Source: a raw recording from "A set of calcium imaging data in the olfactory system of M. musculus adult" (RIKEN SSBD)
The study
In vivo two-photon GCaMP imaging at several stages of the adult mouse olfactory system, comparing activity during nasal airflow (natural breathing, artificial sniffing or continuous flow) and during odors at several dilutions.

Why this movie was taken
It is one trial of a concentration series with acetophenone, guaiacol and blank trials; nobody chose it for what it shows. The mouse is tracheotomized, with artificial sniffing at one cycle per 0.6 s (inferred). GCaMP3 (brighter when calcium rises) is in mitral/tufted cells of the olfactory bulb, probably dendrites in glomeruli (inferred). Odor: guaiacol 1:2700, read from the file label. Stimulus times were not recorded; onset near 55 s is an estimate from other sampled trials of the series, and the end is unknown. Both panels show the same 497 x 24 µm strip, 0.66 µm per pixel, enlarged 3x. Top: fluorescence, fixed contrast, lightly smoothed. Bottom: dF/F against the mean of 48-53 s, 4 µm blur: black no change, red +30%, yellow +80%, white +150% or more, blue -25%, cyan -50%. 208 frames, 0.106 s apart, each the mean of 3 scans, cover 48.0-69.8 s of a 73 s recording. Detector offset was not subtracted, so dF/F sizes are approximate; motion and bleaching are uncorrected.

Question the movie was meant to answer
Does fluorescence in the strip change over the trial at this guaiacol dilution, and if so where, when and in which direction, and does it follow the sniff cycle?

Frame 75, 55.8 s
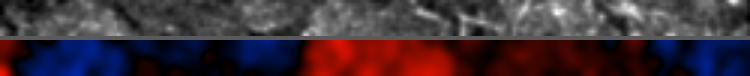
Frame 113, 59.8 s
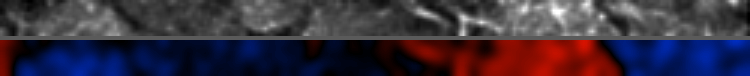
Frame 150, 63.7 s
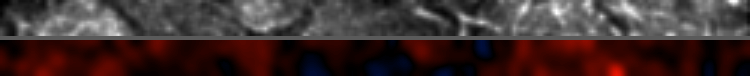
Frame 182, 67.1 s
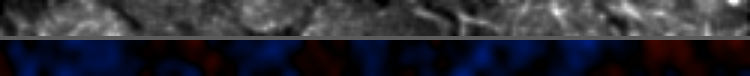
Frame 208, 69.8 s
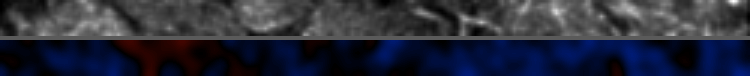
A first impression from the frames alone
A weakly airflow-modulated glomerulus becomes intermittently active mainly after the odor. Seen: it is near or slightly below baseline in many frames during the late odor period (59.8 and 61.1 s), raised from about 61.7 s, and gives separated bursts (notes: 63.2, 66.1, 69.1 s), with strong whole-region signal at 66.0 and 69.2 s. At 69.2 s most neighbours are low. Notes: it also becomes active late in other odor trials and not in the blank. Inference: rebound after inhibition, slowly leaving odor or a late metabolite, or spontaneous activity unmasked after odor. The bursts about 3 s apart are only three events.

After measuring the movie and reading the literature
A quiet smell-processing unit brightens after odors end
One dim glomerulus (a cluster where smell signals are passed on) in one mouse changed little in average brightness during four odor trials, then slowly brightened over several seconds after the odor appeared to end in all four, but not in the single no-odor trial.

What is missing comes first: there is one blank, one mouse and one glomerulus; no inhibition was blocked, receptor axons of this glomerulus were not imaged, and stimulus times are inferred. The cause is untested.

The dim patch between the broad and rounded glomeruli fluctuates as one unit (halves r 0.84-0.99) and follows the 0.6-s sniff about half as strongly as its left neighbour. During odor its mean stays within about 10% of baseline while neighbours change by roughly -50 to +100%.

After the apparent odor end near 61.5 s it brightens in 4 of 4 odor trials and not in 1 of 1 blank: +40, +23, +18 and +15% at 66-69.8 s for acetophenone 1:900 and 1:2700 and guaiacol 1:100 and 1:2700, blank -4%. These gray-panel values are inflated by the contrast floor; the dF/F panel gives +14.9, +9.0, +7.3, +5.9 and -1.4%. Size is uncertain, pattern is not. Within each odor trial every post-odor 3.6-s window exceeds every earlier one, although the lowest ones do not exceed the blank's highest. Only 4-6 of 50 bins along the strip, all in this glomerulus, rise in all four trials, whatever baseline was used.

The reader's bursts near 63, 66 and 69 s exist, but similar bumps occur before odor and in the blank. The better description is that slow fluctuations pause during odor (4/4; blank 0/1), then return on a raised level. The pause suggests inhibition that a low-activity glomerulus can barely show as a fall in mean, so release or rebound is my best guess at about even odds.

Measurements against it: the largest rise follows the trial with no mean suppression; sniff amplitude is not reduced in that trial; the rise takes seconds; left and round also fluctuate less in three of four odor trials; and after acetophenone they rise too (+13 and +9%, against +41 and +22% in dim). Texture correlation falls to 0.94-0.95 in those trials, so a small focus change is not excluded there. The guaiacol trials carry the specificity: neighbours are at or below baseline while dim is up. Disinhibition by the depressed mid patch fails in guaiacol 1:2700; late receptor input remains open.

Averaging and blurring cannot produce a seconds-long rise confined to one glomerulus.

The nearest paper opened, PMC13066794, already describes post-odor glomerular activity and proposes release of inhibition. What is left is one particular case: little mean change during two odors, a pause in slow activity, and a slow late rise after both. The probable source paper (Iwata et al. 2017) could not be read. I rate this a new case of a known kind.

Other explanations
1) Lateral disinhibition by neighbours that fall below baseline (mid patch -35, -32, -28% in three trials): about 15%. Against: in guaiacol 1:2700 mid is back to 0% and dim still rises. 2) Late input (slowly clearing odor, metabolite, end of receptor antagonism): about 15%. For: slow ramp, larger for acetophenone. The odor-period pause would also fit receptor-level suppression. Against: no mean excitation during odor. Untested without receptor-axon imaging. 3) Chance fluctuation or state change: about 10%. For: bumps before odor and in the blank; one blank; baseline drift. Against: 4/4 vs 0/1 and no overlap of post-odor with earlier windows within each trial. 4) A broader post-odor rise or central modulation: about 5%. For: in both acetophenone trials left and round also rise (+13 and +9%), though dim rises more (+41 and +22%). Against: after guaiacol they do not (-3 and -2%; -28 and -19%) while dim does (+14 and +18%). 5) Focus change, motion, spill-over or processing: about 5%. Lateral shift is tiny, but texture correlation falls to 0.94-0.95 in both acetophenone trials, so a small focus change there is not excluded. Spill-over fails in guaiacol 1:100, where neighbours go the other way. The airflow step alone is unlikely: the blank also shows a 55-61.5 s change in neighbours (left -25%) without the late rise.

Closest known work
Nearest: PMC13066794 (opened): imaging of mitral/tufted dendrites in mouse glomeruli; post-odor responses are distinct from and anticorrelated with odor responses, persist, and release of inhibition is proposed; acetophenone is among the odors. Left as new: one glomerulus with little mean change during odor, slow fluctuations that pause during odor, and a multi-second rise after two odors at two doses each under artificial sniffing; I did not find that case in the parts I read. PMC6397952 (opened): cells preferring concentration decrements, on a single-sniff scale; this rise is slower. PMC8059884 (opened): suppression in mitral/tufted cells usually mirrors glutamate input, a warning against a purely local inhibitory cause. PMC13116878 (opened): glomerulus-specific basal activity; no OFF result found in the passages read. PMC3578271 (abstract only): juxtaglomerular neurons code odor offset; different cells. Patterson et al. 2013 (afterimage) recalled from memory, cited in PMC8059884, not read.

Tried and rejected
Post-odor-specific bursting: rejected, bumps occur before odor and in the blank. A 3-s rhythm: rejected, irregular gaps. Spill-over from neighbours: rejected by opposite signs in guaiacol 1:100. Lateral motion: at most 0.2 display px. Uniform brightening of the strip: rejected, though in acetophenone trials the left and round patches rise too. Depressed mid patch as a necessary cause: rejected, absent in guaiacol 1:2700. My first report said percentages were probably too small; a check shows the gray-panel ones are inflated relative to the dF/F panel. An earlier fluctuation test filtered across window edges; repeated within windows in a check, same direction. First registration script crashed, rerun in a check. Averaging of 3 scans, 4-um blur and 8-bit display cannot create a seconds-long rise in one glomerulus, but they do smooth borders and hide single dendrites.

